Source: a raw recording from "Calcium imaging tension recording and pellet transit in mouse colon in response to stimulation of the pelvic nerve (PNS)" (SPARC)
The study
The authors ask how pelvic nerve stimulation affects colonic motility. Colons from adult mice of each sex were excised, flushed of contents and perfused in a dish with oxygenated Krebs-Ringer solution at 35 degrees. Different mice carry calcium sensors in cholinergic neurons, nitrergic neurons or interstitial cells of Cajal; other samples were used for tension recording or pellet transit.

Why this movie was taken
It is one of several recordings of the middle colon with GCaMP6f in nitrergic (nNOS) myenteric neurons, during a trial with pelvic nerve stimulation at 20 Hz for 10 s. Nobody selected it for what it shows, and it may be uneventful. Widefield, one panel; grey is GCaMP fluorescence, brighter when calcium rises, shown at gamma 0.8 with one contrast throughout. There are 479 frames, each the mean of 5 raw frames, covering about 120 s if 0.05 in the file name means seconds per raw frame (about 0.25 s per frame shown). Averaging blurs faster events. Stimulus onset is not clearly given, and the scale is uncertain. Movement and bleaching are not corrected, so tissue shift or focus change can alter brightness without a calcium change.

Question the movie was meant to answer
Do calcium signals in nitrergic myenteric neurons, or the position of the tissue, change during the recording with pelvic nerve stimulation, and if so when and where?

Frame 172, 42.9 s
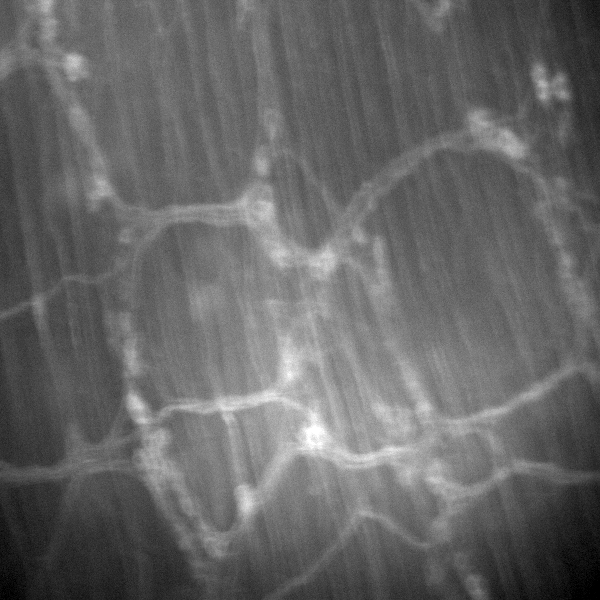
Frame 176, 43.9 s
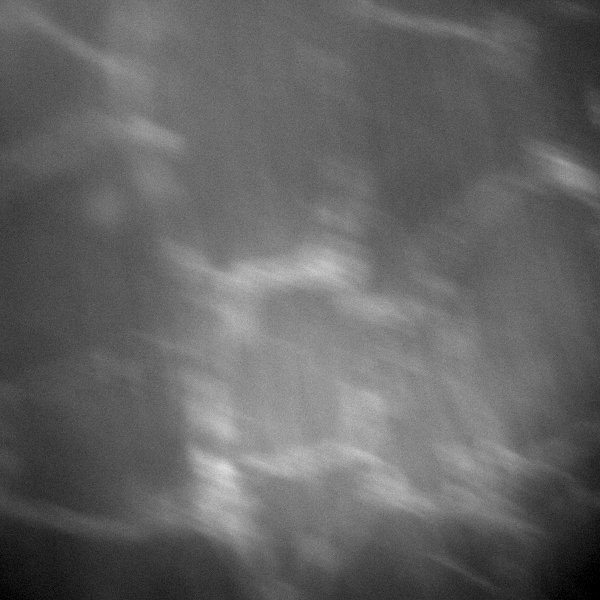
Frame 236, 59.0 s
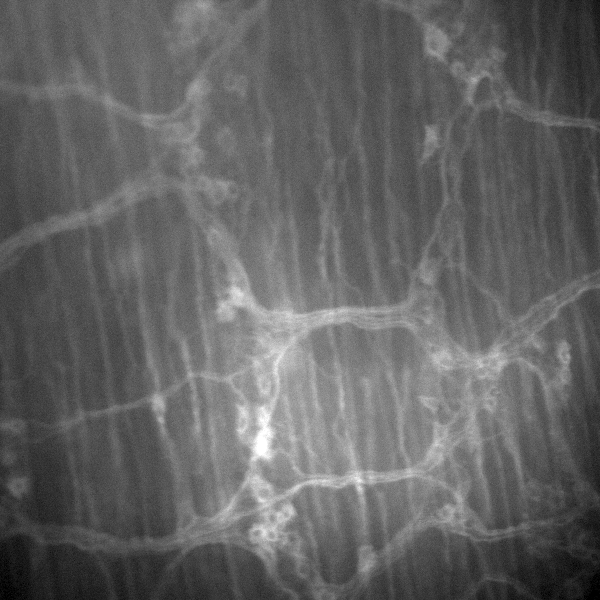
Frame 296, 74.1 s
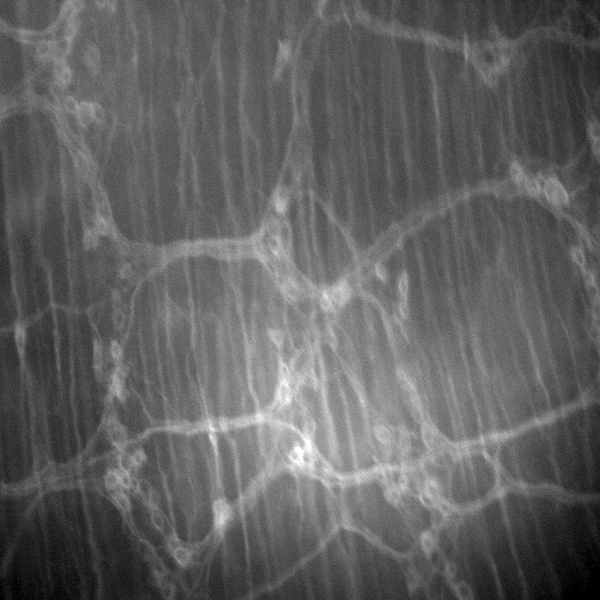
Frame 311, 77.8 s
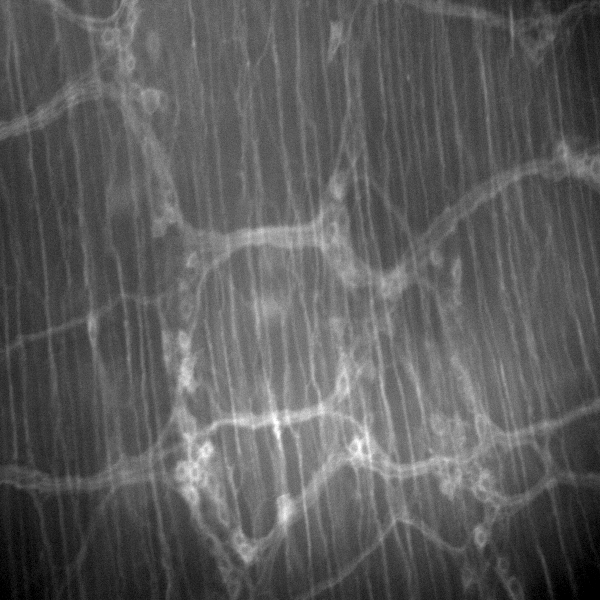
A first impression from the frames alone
One soma shuts off while its immediate neighbours stay bright. At 51.2 and 54.7 s this soma is among the brightest in the chain. By 58.2 to 59.0 s it is much dimmer, yet the soma group just above it stays near the top of the display range and soma rings are sharp. The cell moves toward the better-lit centre as it fades, so illumination should have brightened it. This is the cleanest cell-specific change in the movie, and it occurs while the circular muscle is held short. In principle, loss of inhibitory neuron activity would help sustain contraction, but that link is inference.

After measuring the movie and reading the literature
One gut neuron dims while nearby cells hold
During a gut contraction in a trial with pelvic nerve stimulation, one bright nitric-oxide-type nerve cell dimmed by about a fifth in roughly two seconds while five of the six nearby cells that could be measured barely changed, which fits a response type already published for these cells.

The result is one neuron in one movie, and it did not repeat reliably in three others. Raw traces first suggested a ganglion in which cells switch off one after another. Dividing each cell by its local background removed most of that: the upper clump's later fade, the left soma and the fibre tract follow a common dimming. The apparent opposite changes in 22_0525 vanish in the same way, 22_0527 is not cell-specific, and 22_0523 was too blurred.

What survives is the soma that was flagged. After a tissue jump at 43.6-45 s it is very bright, and around 57.4 s it falls by 21% relative to local background. Five of six measurable neighbours change by 7% or less. The sixth, D2, falls 12%, and a seventh is too clipped to use. Subtracting a fixed muscle patch instead makes D1 and D2 fall by 25% and 38%, against 47% for the target, and several rings share its timing, so the fall is not perfectly isolated. Focus matching in three separate patches leaves it unchanged, and cells above and below at nearly the same horizontal position hold steady. A rough illumination map removes about a third of it.

The averaging of five raw frames cannot produce the fall, which lasts several shown frames, but it hides faster oscillations. Clipping at the display ceiling makes the fall a lower bound. Widefield projection could mix in light from cells above or below.

Two parts of the first description need changing. The 'ring-shaped neighbour' falls with the soma, shares its outline and one nucleus, and is probably the same neuron. The cell does not clearly move into better light.

In the nearest paper I opened, PMC11937701, probably from the same group, some nitrergic neurons fall silent just before contraction and others light up just after onset, for 10-12 s or for the rest of it. About 13 s from the jump to the fall is close to the short class, but onset and resting brightness were lost in the blur and the scale is unknown, so the class is inferred. That paper does not describe nitrergic traces under pelvic nerve stimulation in the passages I read; one such example is all that is left as new.

The suggestion that losing this cell's activity helps hold the contraction is untested and not supported: mesh height has no step at the switch-off, and the authors give the likely inhibitory motor role to cells that stop before contraction. This is an ordinary observation, cleaner in one cell than in its surroundings, and worth little beyond a note.

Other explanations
- Defocus or depth (about 12%). For: overall focus drops during the fall (12 to 7) and D2 dips. Against: an equal or worse focus at 53-54.9 s left A bright, and three separate local focus matches all leave A -22 to -23% raw.
- Illumination and drift (about 8%). For: the cell moves 72 px left; muscle to its left dims 110 to 102; the illumination map removes about a third of the fall. Against: somata above (C2) and below (D1, D4) at nearly the same x bracket it and change +4, -4, 0% raw.
- Stray light or overlap from an unseen cell (about 5%). Against: outline and nucleus persist. Cannot be excluded in widefield.
- Bleaching (<3%). Against: a step between near-flat levels, and flat neighbours. The later brightening at 82 s is shared by others and is not used.
- Clipping (<2%): it hides the peak and cannot create a fall.
- An 'off' motor neuron ceasing tonic activity (about 10%, as class). Against: published off cells stop just before onset.

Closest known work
- PMC11937701 (opened), the nearest. Same: nitrergic neurons with transient or sustained responses during contractions of mouse middle colon. Differs: examples read are spontaneous or proximally evoked. Left as new here: only one example in a trial with pelvic nerve stimulation.
- PMC4639702 (opened). Same: some nNOS-GCaMP3 neurons lower and others raise calcium at the motor complex. Differs: GCaMP3, preliminary, no short/long split in the passages read.
- PMC3796268 (not opened, abstract only): motor complexes in nNOS knockout mice; background.

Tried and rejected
- Staggered offsets at 62-63 s in the clump and left soma, and tract switch-off: rejected after local normalisation.
- Opposite changes in 22_0525 and 22_0527 as replication: rejected.
- A/C ratio: C clipped up to 88%.
- A and B as two cells: unlikely.
- Re-brightening at 82 s as evidence against bleaching: dropped, other cells brighten too.
- Tracking through the jump: fails in the blur.
- A first replicate run stopped on a cell leaving the field; rerun.

